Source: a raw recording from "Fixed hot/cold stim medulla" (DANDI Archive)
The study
The authors image live larval zebrafish by two-photon microscopy while water flowing past them is warmed and cooled, and ask how medulla neurons represent hot and cold. Optical planes are recorded one after another, each during its own run of the temperature sequence.

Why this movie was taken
It is one of many such recordings, not chosen for what it shows, and may be uneventful. The larva is 5 days old, nac -/-, Elavl3-H2B:GCaMP6s; the calcium indicator is in neuronal nuclei, and each small spot is a nucleus that brightens when its neuron is active. One grey panel shows a single plane aimed at the medulla; neighbouring regions may be included, and the picture may be rotated or mirrored. The clip covers 0-1068 s in 171 frames, each a 6.3 s average, so faster changes are blurred. Pixels are 0.893 µm; contrast is fixed. Smoothed 1.3 px; no motion or bleaching correction; speckle is photon noise and focus can drift. Approximate temperatures: start 24.5 °C; 18.6 at 78 s; 24.3 at 101 s; 29.8 at 165 s; 32.2 at 222 s; about 18 at 418-498 s; about 25 at 542-626 s; about 31.6 at 659-729 s; 25.3 at 809 s; about 18 at 924-971 s; 28.2 at 1007 s; 24.6 at 1051 s; 28.9 at the end.

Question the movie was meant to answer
Does nuclear calcium fluorescence in this plane change with water temperature, and if so where and when?

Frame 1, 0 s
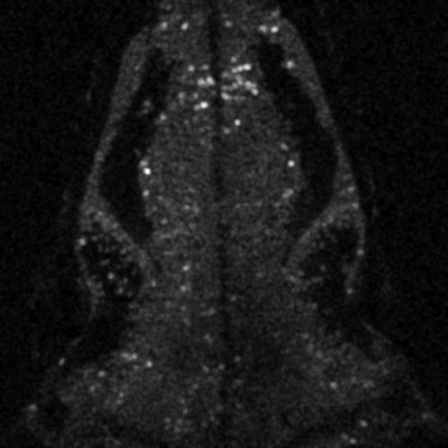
The hindbrain of a living 5-day-old zebrafish larva is being filmed as water near its starting temperature, about 24.5 °C, flows past. Two roughly symmetrical halves flank a dark midline, and neighbouring regions are probably included; the narrower end probably leads toward the spinal cord, though one plane does not settle this. From other work in larval zebrafish, trigeminal sensory neurons detect heating and send signals into the medulla, where neurons respond to temperature level or to its change and help shape swimming. Cold coding is less understood, so the coming cooling and warming will test whether separate neurons respond to each.

GCaMP6s in neuronal nuclei reports spiking indirectly: activity raises calcium, which spreads into the nucleus and decays over seconds, so brief bursts appear as slow, smoothed signals.

At this moment most nuclei form a dim, even background, while a sparse minority is bright. The densest group lies on both sides of the midline toward the narrow end, with smaller sets along the lateral margins; the closer view shows only scattered, modestly bright nuclei. These may be tonically active neurons, but high indicator expression could look the same in one frame. No temperature response can be assigned yet.

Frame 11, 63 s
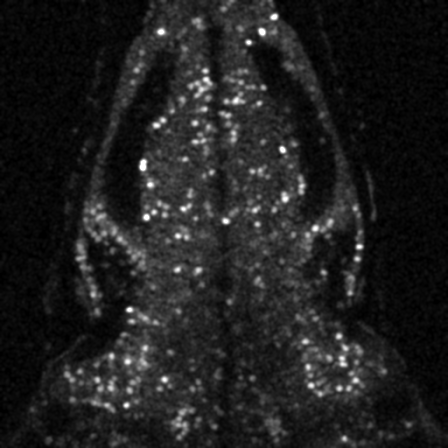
Many neurons in this plane raise their nuclear calcium as the water cools toward its 18.6 °C trough. The rise is progressive and bilateral: from about 31 s, nuclei brighten in two lateral clusters at the broader, probably rostral end. By 44-63 s they are joined by nuclei along the lateral margins and bands, and by scattered cells through the medial hindbrain. Individual nuclei, such as one at the tissue edge beside a lateral cluster, keep their places among their neighbours and brighten steadily, while the dim background rises only by about a tenth, which argues against a uniform optical effect.

Sustained firing driven by cold or falling temperature probably underlies this, with GCaMP6s integrating the spikes. Slower calcium clearance in cooler cells, or arousal, could contribute. The ongoing ramp cannot yet separate cold level from rate of cooling.

The whole tissue also slides about 3 µm toward the broad end as it cools, so some depth change may accompany the cooling. A faster shift between 0 and 13 s makes the first frame a poor baseline; 13-19 s is better.

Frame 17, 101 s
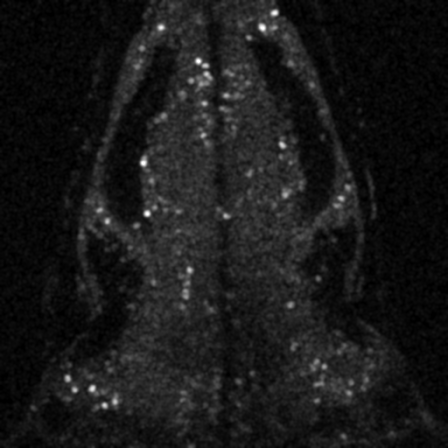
Neurons activated during cooling reach their broadest activity near the 18.6 °C trough, then most fall silent as the water rewarms. More nuclei in the medial hindbrain and lateral bands brighten through 75-82 s; the population is clearly fading by 88 s and is mostly dim by 94-101 s, when the water is back near 24.3 °C. The quick bilateral loss, while background tissue stays visible, suggests that cold-related drive has ended and nuclear calcium is being cleared, perhaps faster in warmer cells.

The shutdown is uneven. Nuclei along the lateral edge and beside the midline toward the narrow end persist, consistent with slower decay or tonic activity. A short file of nuclei beside the midline stands out at 94-101 s, but its cells were already brightening at 75-88 s, so it is mainly left behind as its neighbours fade and need not respond to warming. The tissue slides back about 4 µm toward the narrow end as it warms, which may also bring other cells into focus.

Level and rate of cooling remain unseparated, since both reverse at the trough; the later cold hold will test this.

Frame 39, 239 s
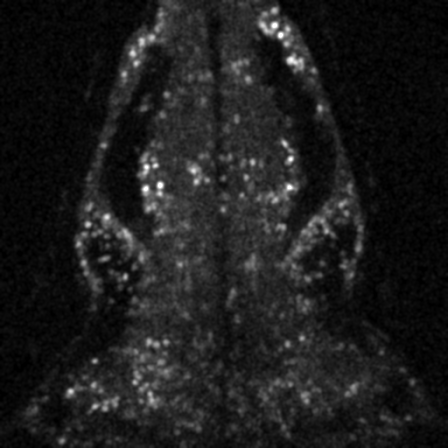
Neurons along both outer edges of the medial hindbrain are strongly recruited as the water passes about 31 °C on its way to the 32.2 °C peak at 222 s. Warming to 29.8 °C at 165 s brought no such response; by 214 s dense bilateral groups are bright, and most stay active at 239 s, joined by a medial cluster. Neurons of both lateral margins near the narrow end follow some 15 s later, from 226-232 s. This suggests a heat threshold near 30-31 °C, probably driven by trigeminal heat input, although slow integration of warming or arousal could contribute. Streaked medial tissue at 220-226 s and changed nuclei within the loops point to movement and a focus shift, but paired groups on a steady background favour real activity.

A burst at 107 s, near 24.6 °C, brightens the medial hindbrain, its edges and the margins and has largely faded one average later, so it is probably spontaneous or motor-related. The midline file stays bright to 144 s, fades by 170 s and returns at 182-201 s as the water eases to about 28 °C, so it does not track warm level, and focus may explain part of its coming and going.

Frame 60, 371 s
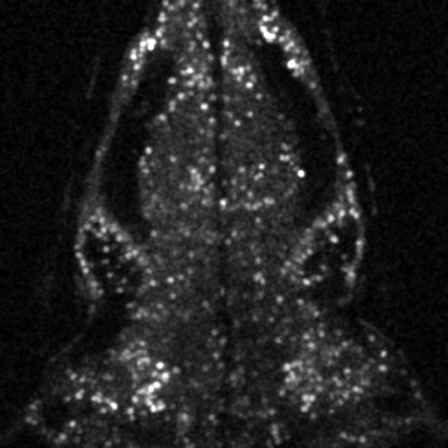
Hot-period and cool-period populations change places as the water leaves its hot hold, near 31.5 °C until 307 s, and cools to about 24 °C. The groups along the medial hindbrain's edges stay bright through the hold, lose most of their gain by 320 s, at about 30 °C, and are mostly dim by 352 s. Their long activity thus matches water that was still hot, as a heat-level signal would, though a small depth change at 314-320 s may sharpen the fall.

The lateral-margin neurons near the narrow end differ: on both sides they stay fully bright to 371 s, more than 60 s into cooling. The decay reported for H2B-GCaMP6s is 3.5-4.1 s (PMC8154985), so they probably keep firing, through persistent activity or a new drive from cooling.

Neurons in the broad-end clusters and those flanking the midline toward the narrow end strengthen from about 346-352 s, near 26 °C; by 371 s scattered medial neurons and one intense lateral-edge cell join. This repeats the first cooling's bilateral recruitment. Little of it appears between 31 and 27 °C, so falling temperature alone seems insufficient; cold level, or cooling within a lower range, probably matters more.

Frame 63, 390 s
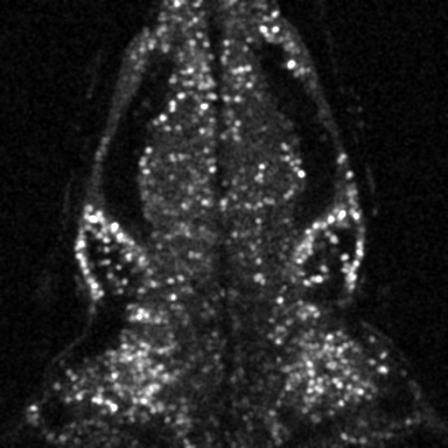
Cold-related recruitment keeps building as the water nears its cold hold, most clearly in neurons on both sides of the broad end. Between 371 and 383 s, with tissue outlines steady, the broad-end clusters fill in gradually, and a small group between one cluster and the adjacent loop of nuclei brightens in place. This graded rise in fixed cells fits sustained firing summed by GCaMP6s.

The step to 390 s is different. Neurons around both lateral loops brighten together by about a fifth, more nuclei appear within the clusters, and the bright file at one cluster's inner edge dims, as does the lateral-margin group near the narrow end, abruptly on one side. Such mixed gains and losses suggest a small focus shift, though a brief arousal or motor-related burst could add to the loop signal, and the margin neurons may be ending their long hot-period activity. Some nuclei, including the intense lateral-edge cell, stay bright in place, so any shift is partial. The loops had been rising gradually on both sides since about 352 s, as they did in the first cooling, so they remain candidates for a cold response even if this single step is not credited to it.

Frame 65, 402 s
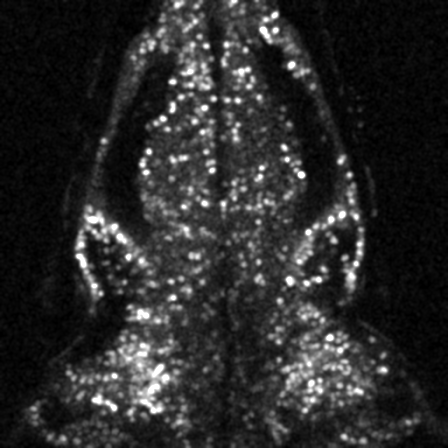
Neurons of the medial hindbrain join the cold-period activity as the water cools through about 20 °C. Between 390 and 396 s the pattern is almost steady, with only small gains in the broad-end clusters. By 402 s, many nuclei on both sides of the midline, from the narrow end to the level of the loops, are brighter, and medial fluorescence as a whole is up by about a sixth. Some, including a close pair between the midline and one loop, were already dimly visible and brighten in place, which fits real firing. A shared burst, from arousal or a swim attempt, could explain such synchrony as well as cold drive.

A bright nucleus also appears beside one loop, and elongated profiles strengthen in one broad-end cluster, but the surrounding pattern of nuclei matches the previous average closely. Rising calcium therefore explains this step better than refocusing does. Whether cold or a shared burst drives the medial gain depends on whether these cells stay active through the hold.

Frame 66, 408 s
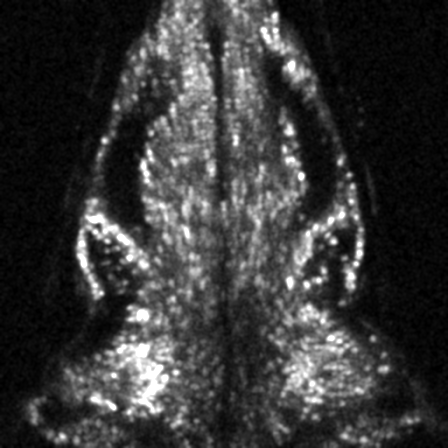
A hindbrain-wide burst of firing begins in this 6.3 s average while the larva moves, perhaps in a swim attempt or struggle. Medial hindbrain nuclei that were discrete at 402 s are smeared along the body axis and merge into a streaky haze. Smearing only spreads light, yet total fluorescence rises by about 30% in one step, the largest step of the recording so far, with gains of about a fifth to a half in every region. The lateral loops and one intense lateral-edge cell stay near their former positions, and the loops brighten by about a quarter without smearing, so calcium itself has risen.

Faint nuclei also appear in the formerly dark space beside the narrow end on one side, so the tissue probably shifted in depth too, and single cells in the medial hindbrain and the broad-end clusters cannot be followed.

The water, near 19 °C, is still cooling, so cold drive may contribute, but movement so soon after the medial gain at 402 s makes arousal or motor activity plausible for both. This average cannot show whether the firing or the movement came first.

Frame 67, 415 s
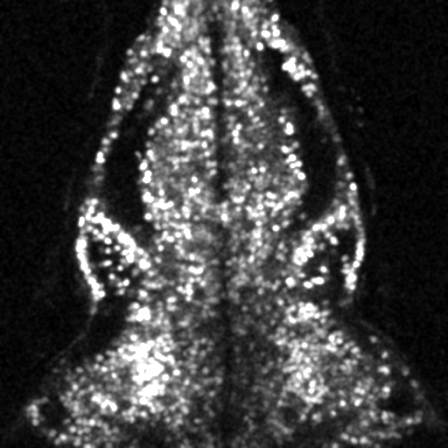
Neurons throughout the hindbrain now appear active together, probably in a brain-wide burst tied to the movement just seen, perhaps a swim attempt or struggle. The larva has become still enough for streaked medial tissue to resolve into separate nuclei, so part of the gain is simply restored sharpness. Sharpening alone is less convincing for the lateral loops, which barely moved at 408 s yet are now brighter on both sides. Nuclei along the lateral margins, near the narrow end and in the outer broad-end clusters also stand out. In nuclear GCaMP6s, calcium from a brief burst lags the spikes, so a peak just after movement is plausible.

Water temperature changes little over these 6 s, so cold drive alone poorly explains so abrupt and widespread a gain. Major outlines have returned, but additional nuclei within one loop leave a residual depth change possible. If this is a motor or arousal burst, it should decay during the cold hold, whereas cold-driven firing should persist.

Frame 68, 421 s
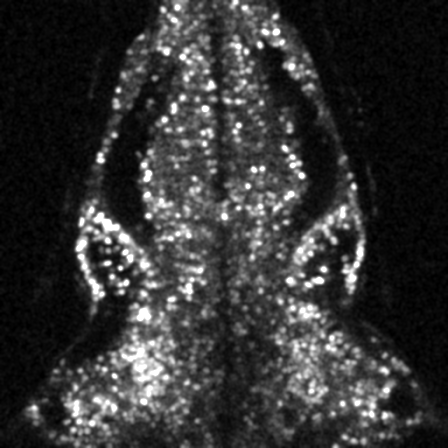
The medial hindbrain burst is already decaying while the water stays near 18 °C, as predicted for a brief motor or arousal event rather than steady cold drive. Many medial nuclei and the haze between them dim together on both sides of the midline, and neurons along the lateral margins near the narrow end fade too, including the intense lateral-edge group. Most landmark nuclei keep their positions, so falling calcium probably explains much of the loss. Its speed is plausible for GCaMP6s once firing stops, as calcium is pumped out and unbinds from the indicator.

The decline is selective. Neurons along the medial hindbrain's outer edges, a file beside the midline and a close pair on one side stay bright, perhaps through tonic activity or high indicator expression. The broad-end clusters also stay active, though their cores weaken, so they remain the better cold candidates. New nuclei at their outer margins suggest some residual depth change.

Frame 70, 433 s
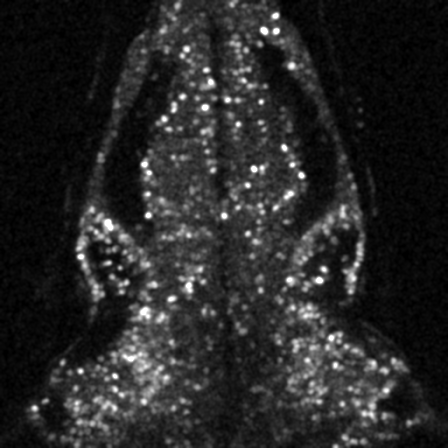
The hindbrain keeps quieting while the water stays near 18 °C, so most of the recent activity was transient rather than a lasting signal of cold level. Neurons of the medial hindbrain, both lateral loops and the lateral margins dim step by step through 427 and 433 s while landmark nuclei stay in place, so falling nuclear calcium explains this better than another large shift. The loops' fading supports a burst tied to movement, with GCaMP6s decaying over many seconds and calcium clearance perhaps slowed by cold.

The broad-end clusters lose brightness on both sides too, especially in their cores. I earlier called them the better candidates for sustained cold coding; that now looks weaker, because they may signal cooling, adapt to cold, or have shared in the burst. Many of their cells remain active.

The persistent neurons now stand out: the medial hindbrain's outer edges, the midline file, the close pair, and a trio near the narrow end. They are probably tonically active or strongly expressing; persistence alone does not make them cold-responsive.

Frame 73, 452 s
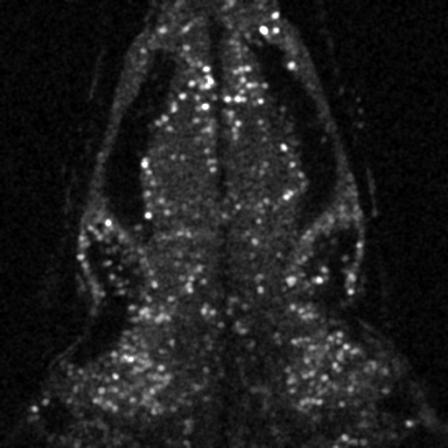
Most hindbrain neurons keep falling quiet at a steady 18 °C, but a group flanking the midline toward the narrow end becomes more conspicuous. The broad-end clusters and both lateral loops fade progressively in place, with the clusters' outer parts losing most, while their inner cores keep discrete active nuclei. Since 415 s the signal has fallen smoothly, with a time constant of roughly 12-19 s. That is several times the 3.5-4.1 s reported for H2B-GCaMP6s (PMC8154985), so firing itself may be waning, as cold responses adapt or the cooling signal ends; slow calcium clearance in cold cells could also account for much of it.

The brightest cells of the paired midline group hold or gain from 440 to 452 s as their neighbours dim, making it a candidate for delayed or sustained cold drive. New elongated profiles near the narrow end leave a small depth change possible there.

The close pair, which I called probably tonically active, is bright at 440 s but mostly lost by 446 s, so that reading was wrong. The trio near the narrow end stays bright, still fitting tonic activity or high expression.

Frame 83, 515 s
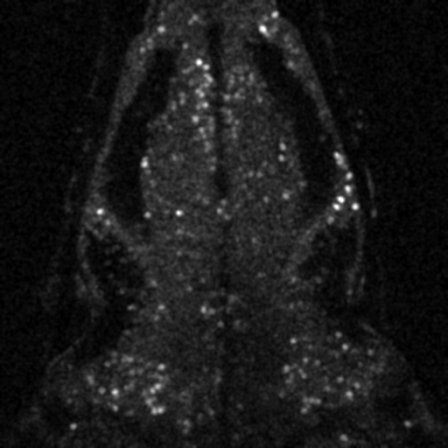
Many remaining active hindbrain neurons fall quiet as the water begins to rewarm after the cold hold. Through 465-503 s, at about 18 °C, both broad-end clusters keep numerous active nuclei, and some medial cells pick up again at 503 s. By 515 s these populations are much dimmer on both sides. This repeats the first rewarming's bilateral shutdown, supporting loss of cold-related drive plus calcium clearance. Haze dims too, so optical loss may contribute, but some nuclei remain bright, so the loss is not uniform.

The paired midline group weakens by 484 s, still in the cold, so my suggestion of sustained cold drive there was wrong; activity lasts longer on one side.

A compact group where one lateral margin meets its loop behaves differently: it strengthens from 471 s, peaks around 496 s and stays bright at 515 s. Nuclei at this spot were also bright during the preceding cooling and dimmed by 446 s, and they flashed at 107 s in water near 24.6 °C, so cold is not required for their activity. A delayed cold response remains possible, but so do intermittent firing and slow tilt or focus drift. The rise precedes rewarming, so warming did not trigger it.

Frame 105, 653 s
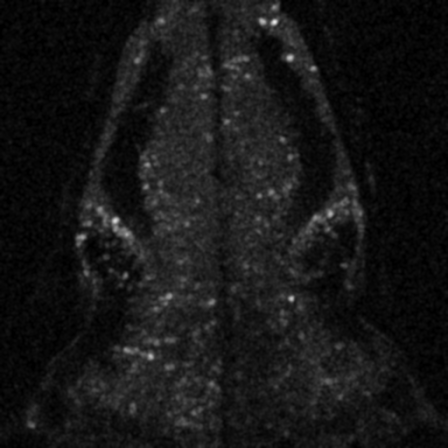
The hindbrain settles into a sparse, mostly stable pattern at about 25 °C, then reorganises as heating resumes. The compact group at one margin-loop junction dims by 534 s, flickers once at 540 s and is nearly gone by 547 s. Small groups flanking the midline toward the narrow end, and cells along the medial hindbrain's outer edges, stay active through 628 s. They therefore need no cold, and probably fire tonically at mild temperatures. At 603 s a burst brightens the medial hindbrain and its edges by about 15-30% on both sides and is gone one average later; nothing in the water changed, so it is probably spontaneous or motor-related. The broad-end clusters keep scattered active nuclei to 584 s, then weaken before heating begins.

By 653 s, near 30.5 °C, the midline and edge cells dim while neurons bordering both lateral loops brighten slightly. Between 628 and 653 s, however, the tissue slides about 3 µm toward the narrow end, elongated profiles replace the broad-end nuclei and different nuclei fill one loop. A depth shift linked to the warming probably explains much of both changes, so neither can yet be credited to heat.

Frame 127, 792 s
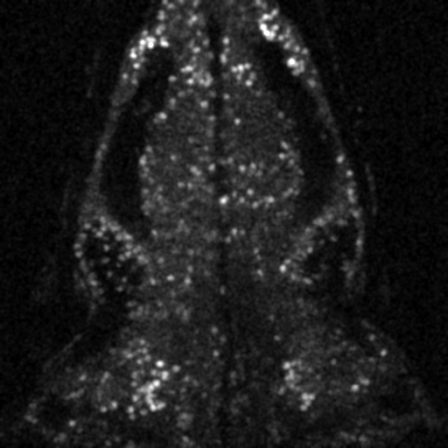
Heat again recruits neurons along both edges of the medial hindbrain, and cooling then hands activity to other groups. The edge groups, dark at 653 s, light up at 660 s as the water reaches 31.7 °C, within a wider burst that also brightens medial neurons and passes quickly. The edge groups outlive it: they stay active through the hot hold to 729 s, joined by a medial cluster by 697 s, and fade from about 766 s as the water falls below 29 °C. This repeats the first heat cycle, including an onset near 31 °C, and strengthens the case for real heat drive.

The lateral-margin neurons near the narrow end also repeat their earlier course. They brighten from 672-678 s, after the edges, and are still at full brightness at 792 s, about 60 s into cooling, so they are recruited during heat but outlast it.

As cooling proceeds, neurons flanking the midline at the narrow end recover, and both broad-end clusters intensify from about 760 s, before the water reaches 25.3 °C. Cold level is therefore not required for this recruitment; falling temperature or relief from heat may drive it. The loops stay active through both phases, so they do not look selective for heat.

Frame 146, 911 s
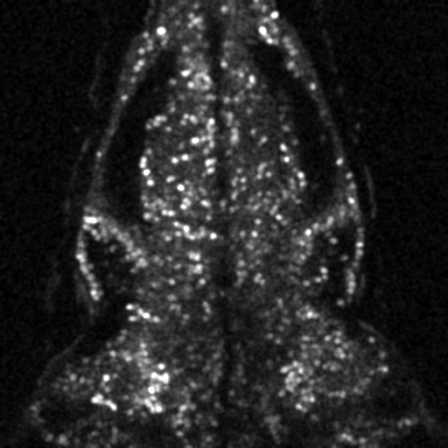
Hindbrain neurons first fall quiet, then are recruited en masse as the water nears about 18 °C. The broad-end clusters and narrow-end margins dim through 804-854 s. Cooling has almost stopped by then, with the water drifting only from 25.3 to about 24.5 °C, so this loss fits a drive from falling temperature that ends, or a relief from heat that wears off. Nuclei inside the loops vanish by 854 s, so a depth shift probably adds to this loss.

Cold-range recruitment then builds on both sides once cooling resumes at 868 s. Cells along the medial hindbrain's outer edges lead by 873 s, and the broad-end clusters strengthen by 892 s. A small group between one cluster and its loop grows in place from one bright nucleus to several, echoing its gain before the previous cold hold and favouring reproducible cold drive, probably with a threshold well below 25 °C when no heat has come just before.

By 911 s medial neurons and the loop margins brighten steeply. The water is still cooling steadily, from about 21.7 to 19.8 °C since 892 s, so a second threshold near 20 °C could explain the surge; a motor or arousal burst, as suspected at 415 s, may also be superimposed. Persistence through the hold would favour cold.

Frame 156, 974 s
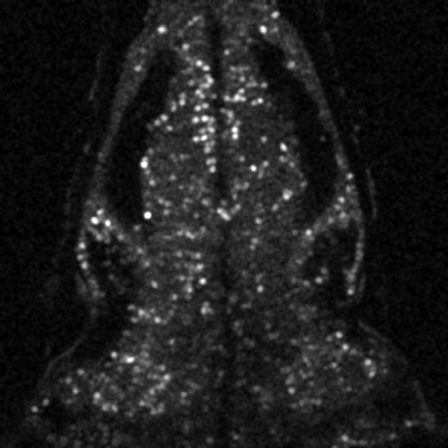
Hindbrain neurons respond to the arrival at 18 °C mainly with a transient, which peaks and then wanes while the water stays cold. Medial neurons, loop margins and both broad-end clusters reach their maximum at 917-930 s, as the cooling ramp ends, dim clearly by 942 s and keep fading to 974 s. Most of this loss precedes rewarming. Its time constant, about 40 s, is far beyond the 3.5-4.1 s reported for H2B-GCaMP6s (PMC8154985) and slower than the fall after 415 s in equally cold water, so neurons probably keep firing while their drive adapts, or follow cooling more than cold level. The small group between one cluster and its loop also weakens, suggesting a reproducible but adapting response.

This repeats the sequence of the earlier cold hold without obvious movement blur, so attributing that wave mainly to a motor burst now looks too narrow; cold-evoked arousal could link the two.

Paired files beside the midline toward the narrow end remain active as neighbours fade, again resembling the earlier hold, and one lateral-edge neuron stays bright from 924 s. These may carry longer-lasting cold drive, although an elongated midline profile appearing by 955 s suggests a small depth shift.

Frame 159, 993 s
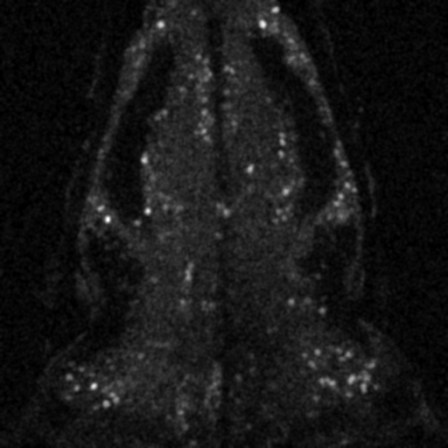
Cold-period activity collapses across the hindbrain as the water rewarms quickly, the third such shutdown in this recording. By 980 s, medial neurons, loop margins and the broad-end clusters dim together while landmark nuclei stay in place, so this first loss is probably real: cold-related drive ends and calcium is cleared, perhaps faster in warmer cells.

The paired midline files that outlasted the hold fade too, on both sides, and are sparse by 993 s. This fits cold-dependent drive better than the tonic firing I inferred for this region at 25 °C, although different cells may be in view.

From 986 s the tissue shifts toward the narrow end and probably in depth. Elongated profiles appear beside the broad-end midline, the loops nearly vanish, and different nuclei occupy the clusters. Apparent gains along the narrow-end margins and at one medial edge therefore cannot yet be called warming responses. One lateral-edge neuron stays bright, though weaker, so its activity does not depend strictly on cold.

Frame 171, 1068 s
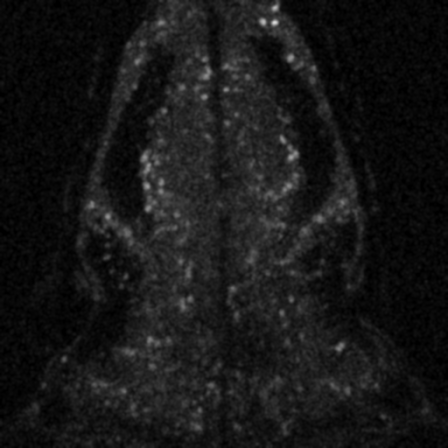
Neurons flanking the midline toward the narrow end recover as the water falls back from about 28 °C, then quiet again as it rewarms. The paired groups strengthen from 1030 s, stay bright through 1055 s near 25 °C and weaken by 1068 s near 28.9 °C. Their return at a mild temperature weakens the cold dependence I proposed at 993 s and again favours activity in the mild range. The broad-end clusters dim by 1018 s, partly recover by 1043 s as the water cools, and are mostly lost by 1068 s.

At 1011 s, near 28.3 °C, a burst brightens the medial hindbrain and its edges by about a third and has mostly faded one average later; it is too brief to be the sustained heat response seen earlier and is probably spontaneous or motor-related.

By 1068 s, rows of neurons along both medial-hindbrain edges brighten at the places occupied in the two heat cycles. Heat drive is plausible, but this would be below the earlier apparent threshold. Curved profiles beside the midline and newly visible loop nuclei make a depth shift a strong alternative.

A one-sided file between the midline and one loop brightens at 1005 and 1030 s but dims between, so it follows no clear temperature pattern; intermittent firing or small movements could explain it.

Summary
Temperature signals from the skin, probably carried largely by trigeminal sensory neurons, reach hindbrain neurons, whose spiking raises nuclear calcium over seconds. Here the strongest response accompanied cooling into the cold. As the water neared 18 °C, broad-end clusters, medial neurons, lateral margins and loops brightened on both sides (31-82, 352-421 and 873-930 s). In both cold holds, much of this activity waned before rewarming, and rewarming brought further bilateral quieting (88-101, 515 and 980 s). The larva moved at 408 s, when a hindbrain-wide rise began that peaked at 415 s. Heating recruited two smaller groups. Neurons along the medial hindbrain's edges switched on near 31 °C (214 and 660 s), stayed active through the hot holds and faded after cooling began. Neurons of the lateral margins near the narrow end followed about 15 s later and outlasted both hot holds by about 60-75 s. Groups flanking the midline toward the narrow end were often active at mild temperatures. Brief bursts at 107, 603 and 1011 s had no matching temperature change and may be spontaneous or motor-related. The tissue also moved with temperature, by up to about 8 µm along the body axis, and shifts in depth repeatedly changed which cells were in view.

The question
Yes, with limits. Nuclear fluorescence changes with temperature. Cold-period recruitment is widespread, bilateral and seen in all three coolings into the cold (63-82, 390-421 and 911-930 s), against sparse activity at 0 and 1068 s. A second plane of this fish and one plane of another fish also peak at 75, 408-415 and 924-930 s. Heat-related activity is weaker and lies along the medial hindbrain's edges and the narrow-end lateral margins (239-302 and 697-748 s). The edge rows at 1068 s, near 28.9 °C, may be heat-driven or brought in by refocusing. Because displacement follows temperature, focus changes are not independent of the stimulus; groups that wane during steady holds, or outlast them, are harder to explain by focus. Direction of change probably matters as well as level: near 25 °C, broad-end clusters were brighter while the water was cooling from heat (358-364 and 798-810 s) than at a steady mild temperature. Relief from heat, arousal and movement are not separated from this, and without depth-corrected single-cell traces the movie cannot establish separate hot and cold neurons.

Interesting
1. The cold-period population wanes at a steady 18 °C (421-452 and 930-974 s). After 930 s the fall is far slower than indicator decay, so drive probably adapts or follows cooling; after 415 s, slow clearance in cold cells could explain much of it. I am confident of the decline, less of its cause. Varying cooling rate and hold length, with depth-corrected single-cell traces, would separate these.

2. Lateral-margin neurons near the narrow end stay bright for about 75 s after the first hot hold ends at 307 s and for about 70 s after the second ends at 729 s, while the edge neurons fade sooner. Recurrent circuits might hold a heat signal or a lasting behavioural state, or cooling might take over the drive. My confidence is moderate, because both sides and both cycles agree but focus drifted. Heat pulses of different lengths, followed by warm rather than cooling water, with volumetric imaging, would test it.

3. The hindbrain-wide rise at 408-415 s accompanies movement, and a similar wave at 911-930 s shows no obvious blur; both come as the water falls through about 20 °C. Cold may trigger arousal that recruits motor circuits with or without swimming. My confidence is high for the movement and low for the link. Recording motor-nerve activity in paralysed larvae would show whether cold-evoked waves occur without fictive swimming.

